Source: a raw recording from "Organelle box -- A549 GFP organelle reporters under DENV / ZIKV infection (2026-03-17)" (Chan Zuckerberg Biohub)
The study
Live human lung adenocarcinoma A549 cells, each well carrying one GFP-tagged organelle marker, are imaged in 3D every 6 h on a spinning-disk confocal, uninfected or after dengue or Zika virus is added. The collection allows comparison of organelles and cell shape across these conditions.

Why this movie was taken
It is one of 9 fields from the dengue well (C2) with this marker; companion movies show Zika (D2) and uninfected (A2) wells. It was not chosen for what it shows and may be uneventful. Left: GFP-tagged H2BC21, a chromatin marker, as a maximum projection that may not span the cells' whole depth (gamma 0.7, fixed contrast, brightest parts can saturate). Right: label-free phase of the same field, one plane, reconstructed from brightfield. 0.353 µm per pixel. Five frames, at 0, 6, 12, 18 and 24 h after the first frame; filming began a few hours after virus was added, and the dose is not given. No channel reports which cells are infected. Cells can move, divide or detach unseen between frames. Bleaching, drift and focus are uncorrected; fields of one well may overlap and are not independent replicates.

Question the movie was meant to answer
In a well given dengue virus, do the number, shape, chromatin pattern or brightness of nuclei, or the appearance of the cells in phase, change over 24 h, and if so how?

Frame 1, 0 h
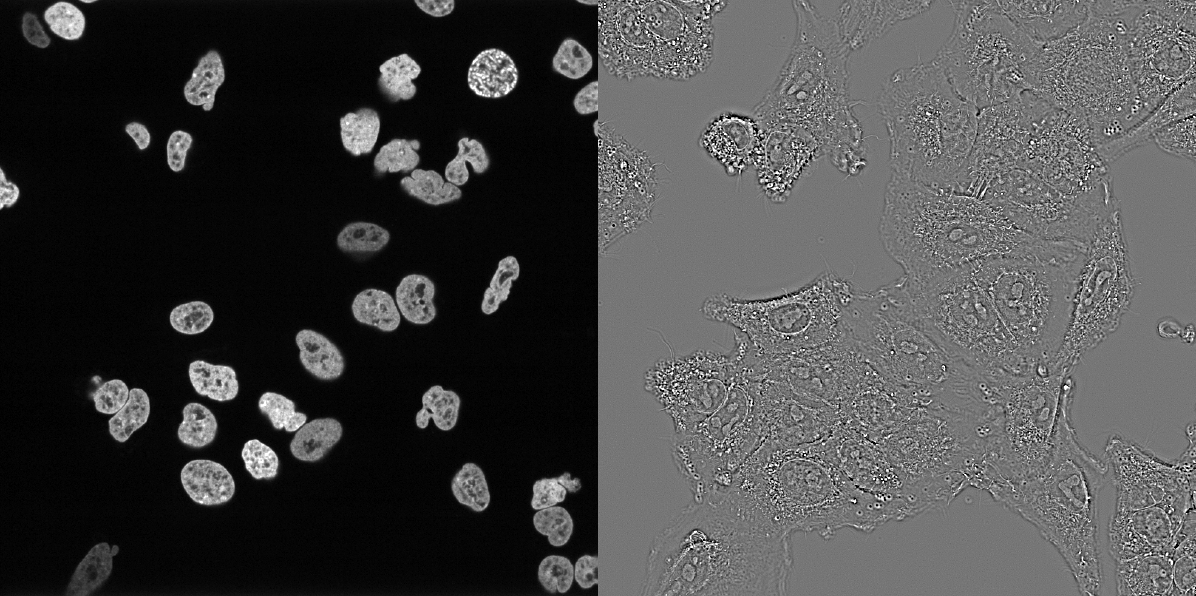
A549 cells package their DNA around histone octamers, and GFP-tagged H2BC21, a form of core histone H2B, reports where that chromatin lies and how tightly it is packed. Dengue virus copies its RNA on ER membranes in the cytoplasm, so nuclear changes would be mostly indirect, through stress, cell-cycle disturbance or death, although other work also places viral capsid and NS5 proteins in the nucleus.

At this first time point, a few hours after virus addition, the population looks largely viable. About three dozen nuclei are nearly all in interphase, with fine-textured chromatin around dark gaps that are mostly nucleoli, which contain little H2B; phase shows dense bodies inside many nuclei. The cells lie in flat, adherent sheets with granular cytoplasm and open substrate between them. One round nucleus near the upper edge has coarsely clumped chromatin in a still-flat cell, probably early prophase.

Many nuclei are lobed, notched or budded. This could be baseline irregularity in an aneuploid cancer line, and it cannot be assigned to dengue here. Two compact, highly granular cells at the edge of a gap have small nuclei without mitotic chromosomes, so they may be poorly spread or stressed. Nuclear brightness varies, probably with tag expression, DNA content and depth.

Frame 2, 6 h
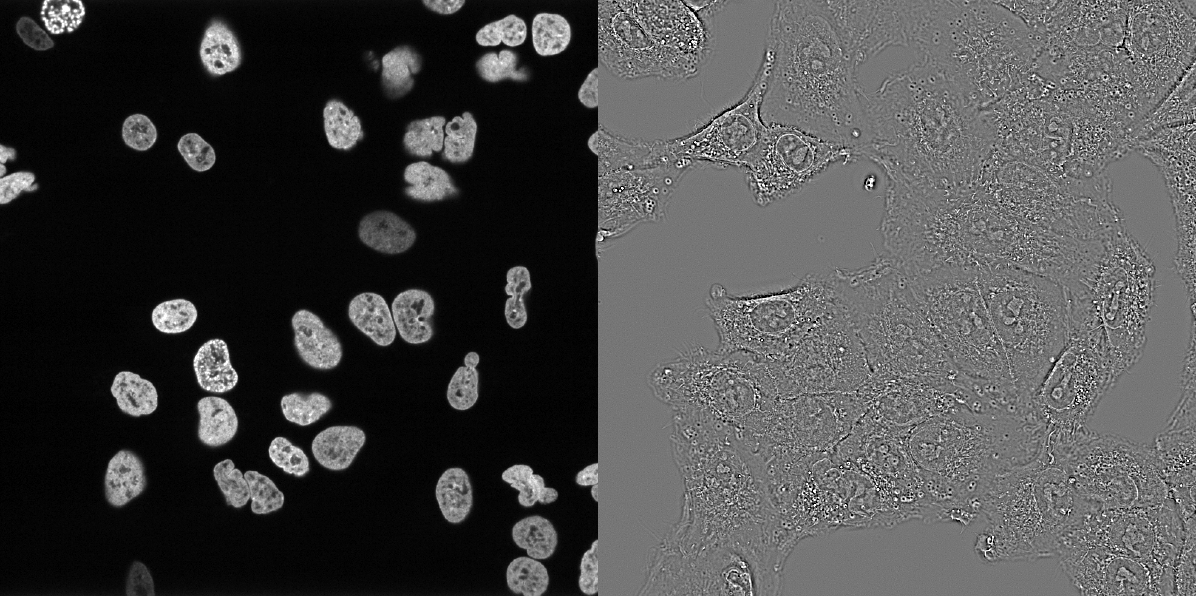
The population is still cycling and spreading, with no sign of widespread cell death. The prophase-like nucleus near the upper edge is gone and there is one more interphase nucleus nearby, so it probably divided. Lower in the sheet, a large oval nucleus has apparently been replaced by a closely apposed, creased pair, probably recent daughters, although neither mitosis was seen and nuclei also moved. Other cells are now condensing DNA: a nucleus at the upper left edge has coarse, bright H2B clumps typical of prophase, and a notched one in the sheet has a sharper, granular pattern that may precede it.

The two compact cells by the gap have flattened and extended processes, and their nuclei look rounder. That weakens my suggestion of stress; they were more likely respreading, perhaps after division.

Lobed and budded nuclei persist, including a dumbbell-shaped one, without an obvious increase. Dengue may be replicating in the cytoplasm, but chromatin shows no recognisable infection effect yet.

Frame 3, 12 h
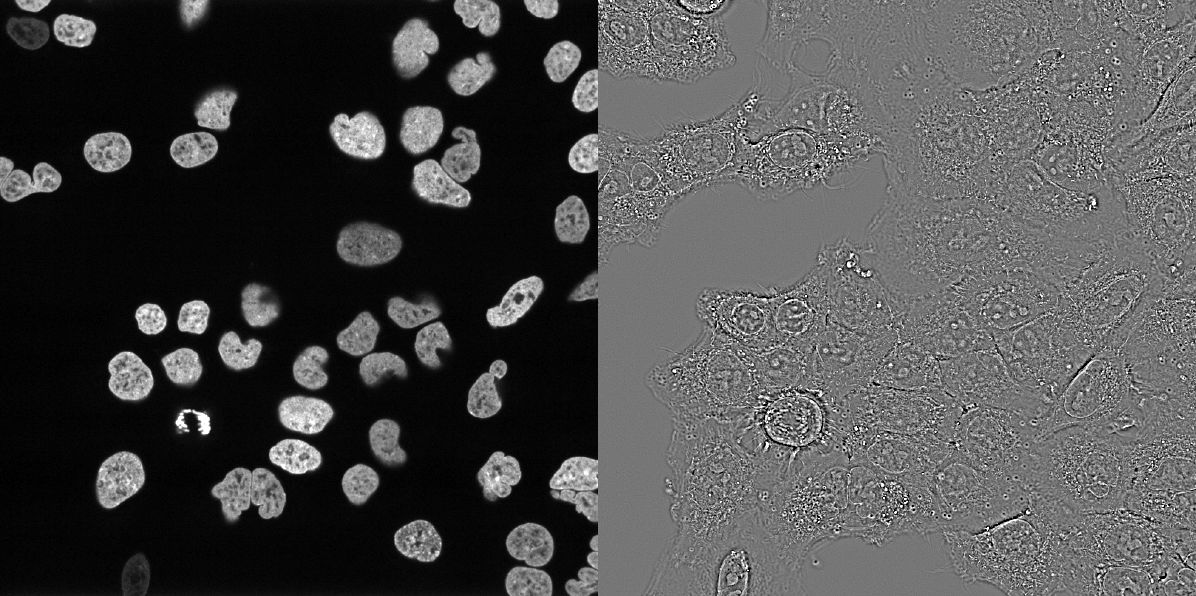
The population has been dividing quickly, so neither arrest nor loss of cells is apparent: nuclei rise from roughly 40 to 50, although some crossed the field edges. In the central sheet, two large neighbouring nuclei have given way to four smaller ones, and a broad nucleus below them to two, most simply by mitosis between frames. The granular notched nucleus and the upper-left prophase nucleus are also gone, with interphase nuclei nearby, which supports the earlier reading that they were entering division.

One cell is caught in mitosis: its H2B is condensed into a bright, open ring, probably prometaphase or metaphase, while the cell has rounded up, still tethered by retraction fibres. Another, near the lower edge of the sheet, holds a nucleus with coarse, granular H2B in a still-flat cell, probably the next to enter prophase.

Several probable daughters are kidney-shaped, so this indentation may partly reflect recent division rather than infection. The budded nucleus has kept its bud, and the apposed pair has enlarged, consistent with interphase growth. So have the nuclei of the two once-compact cells by the gap, which are now large and round. Without the uninfected well, none of this can be attributed to dengue.

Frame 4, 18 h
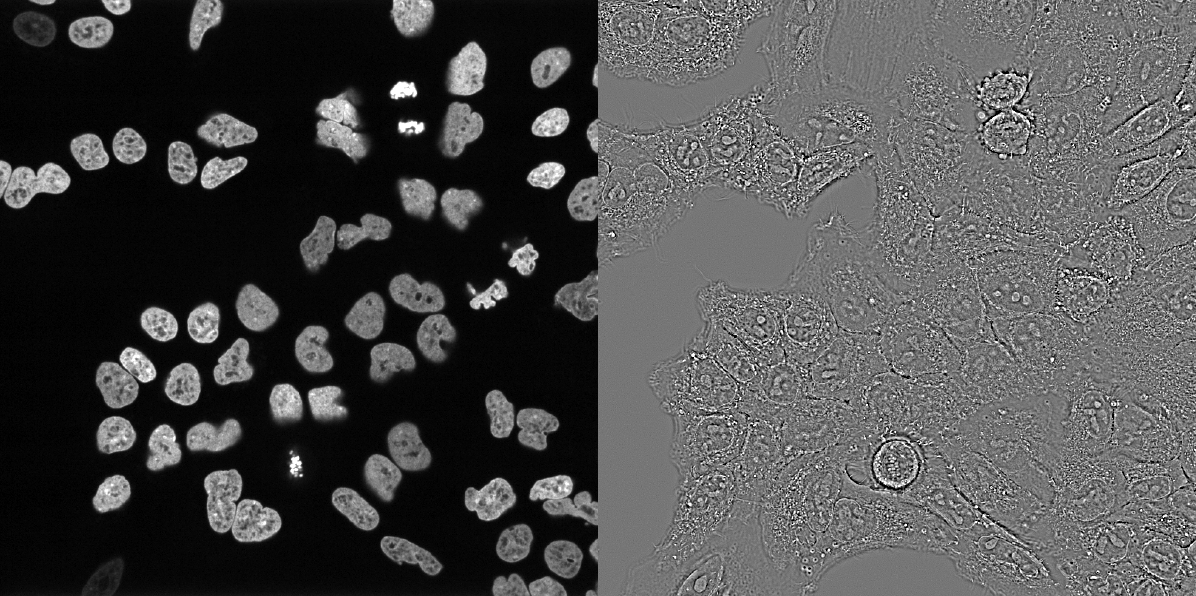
The A549 population is still dividing strongly, with nuclei rising from about 50 to about 70, give or take edge crossings. Three divisions are caught. One cell near the top is in late anaphase or telophase, with two condensed H2B bars in touching rounded cells. Another, lower in the sheet, is rounded around a compact plate, probably metaphase seen edge-on. On the right, two small, bright, lobulated nuclei are probably late-telophase daughters of the elongated nucleus there, the one that was dumbbell-shaped at 6 h. H2B fragments beside them suggest missegregated chromosomes that could become micronuclei, plausible in an aneuploid line without dengue.

Elsewhere, the large oval nucleus and the budded one have each given way to a pair, and no bud remains. The two once-compact cells by the gap have probably each divided too, since four smaller nuclei now stand where their two large ones were; whatever made them compact did not stop their cycle. The former mitotic ring probably produced the two lobed nuclei nearby, so that cell apparently completed division.

The four kidney-shaped nuclei enlarged but mostly kept their indentations, so these outlast mitotic exit. Cells also advanced into the gap. Any infection has not visibly stopped growth or killed many cells.

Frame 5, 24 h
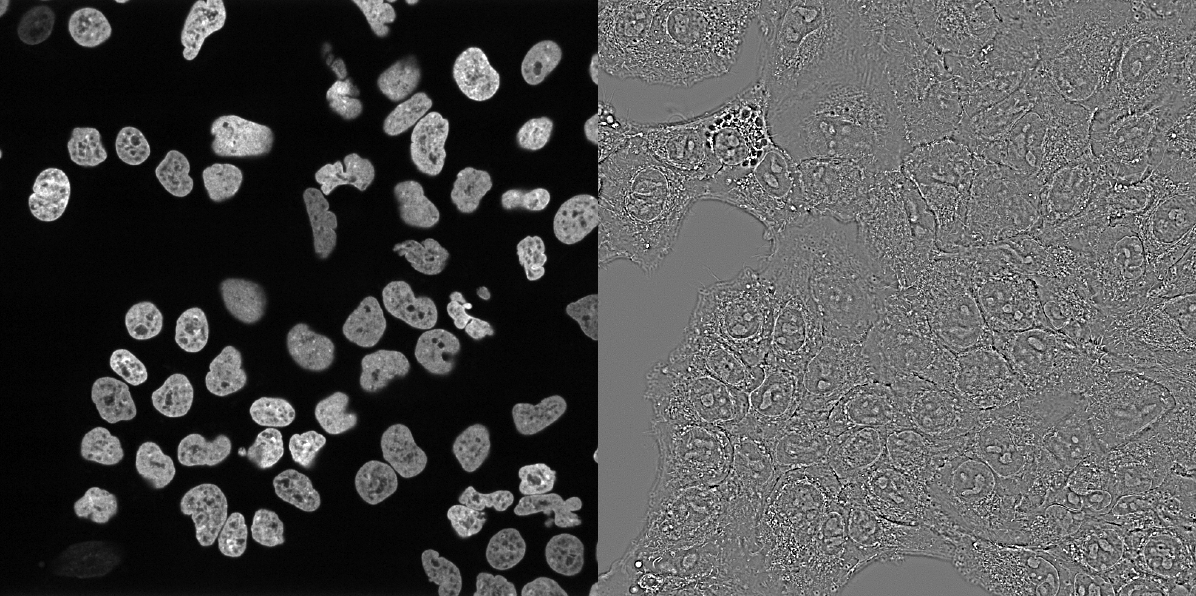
Mitotic exit dominates this interval, and net growth has slowed: nuclei rise only from about 70 to about 74 as the sheet fills most of the field. None has mitotic chromatin, but zero among so few is not evidence of arrest.

Where the lower metaphase cell was, two small lobed nuclei now lie side by side, one with a detached H2B-positive body. The lobulated telophase daughters on the right have decondensed most of their chromatin but stayed misshapen, and a separate body beside one supports missegregation forming micronuclei. Several irregular nuclei also occupy the lower right, so faulty division probably contributes to the lobing. One kidney-shaped nucleus has largely filled out, so indentations can be temporary.

The clearest cytoplasmic change is one cell bordering the upper gap, now packed with vesicles around a nucleus of ordinary texture. It is probably a daughter of one of the once-compact cells that divided before 18 h, so it filled with vesicles soon after an apparently normal division. They look less dense than nucleoli, suggesting fluid vacuoles more than lipid. Flaviviruses, notably Zika, can induce ER-derived vacuolation [PMC6971992], but stress could too, and one unlabelled cell cannot establish infection. Widespread death remains absent.

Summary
The A549 cells, a few hours after dengue virus was added, kept cycling, and tagged H2BC21 followed their chromatin through it. H2B packages DNA, so its signal is textured in interphase and dense when chromosomes condense. At 0 h just under 40 nuclei were nearly all in interphase, with one prophase-like. By 6 h that nucleus had gone, probably through division, and others were condensing. By 12 h large nuclei in the central sheet had given way to pairs of smaller ones, and one rounded cell held a mitotic ring. At 18 h there was a late anaphase or telophase, a probable metaphase and a pair of misshapen telophase daughters. Counting edge nuclei, numbers rose from about 42 at 6 h to 52 at 12 h, 71 at 18 h and 74 at 24 h. Two cells that were compact at 0 h spread, enlarged their nuclei and probably divided by 18 h. Cells spread until the sheet filled most of the field. Most remained flat and adherent, and one became strongly vacuolated by 24 h.

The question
Partly: the changes are clear, but they resemble growth without virus. Nuclear number nearly doubled, mostly between 6 and 18 h. Two uninfected fields rose about 1.9- and 2.3-fold, and three other dengue fields about 1.7-fold; with one well each, that gap is no evidence of slowed growth. Median nuclear area stayed near 200 µm², dipping at 18 h when daughters were many, and interphase texture and brightness ended close to where they began. Lobed and notched nuclei were common at 0 h and did not clearly increase; uninfected wells also held irregular nuclei, some with small H2B bodies beside them. Phase shows a fuller sheet, one vacuolated cell and no widespread death. In other A549 work, DENV-2 lowered mitotic regulators such as PLK1 and cyclin B1 by 28 h [PMC3966871], so a later or sparser effect could be missed here. An infection marker and replicate wells are needed.

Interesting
1. The lobulated telophase daughters at 18 h had H2B fragments nearby, and misshapen chromatin with a separate body remained at 24 h. Their probable parent nucleus was already dumbbell-shaped at 6 h. This suggests missegregation forming micronuclei. I am fairly confident of the faulty division, not of any link to virus. Faster imaging with centromere and lamin markers, compared across wells, would test it.

2. Two very dim nuclei, at the upper left and lower left edges, seem to persist through all five frames without dividing. The upper-left one roughly doubled its projected area while its total signal stayed constant, so it spread out without gaining tag. Low tag expression is the simplest reading of dimness: in an uninfected field a dim nucleus gave way to a dim pair, so dim cells can divide. Whether these two are slow-cycling is a guess; EdU labelling, Ki-67 and total H2B staining would separate these.

3. The cell bordering the upper gap, probably a daughter of a once-compact cell, filled with vesicles between 18 and 24 h while its nucleus kept ordinary texture. Another dengue field has a similar cell at 18 and 24 h, and none stood out in two uninfected fields, too few to conclude from. Infection, stress or lipid storage are all possible. Staining for dengue NS3 or double-stranded RNA, with ER, lysosome and lipid dyes, would identify the cause.

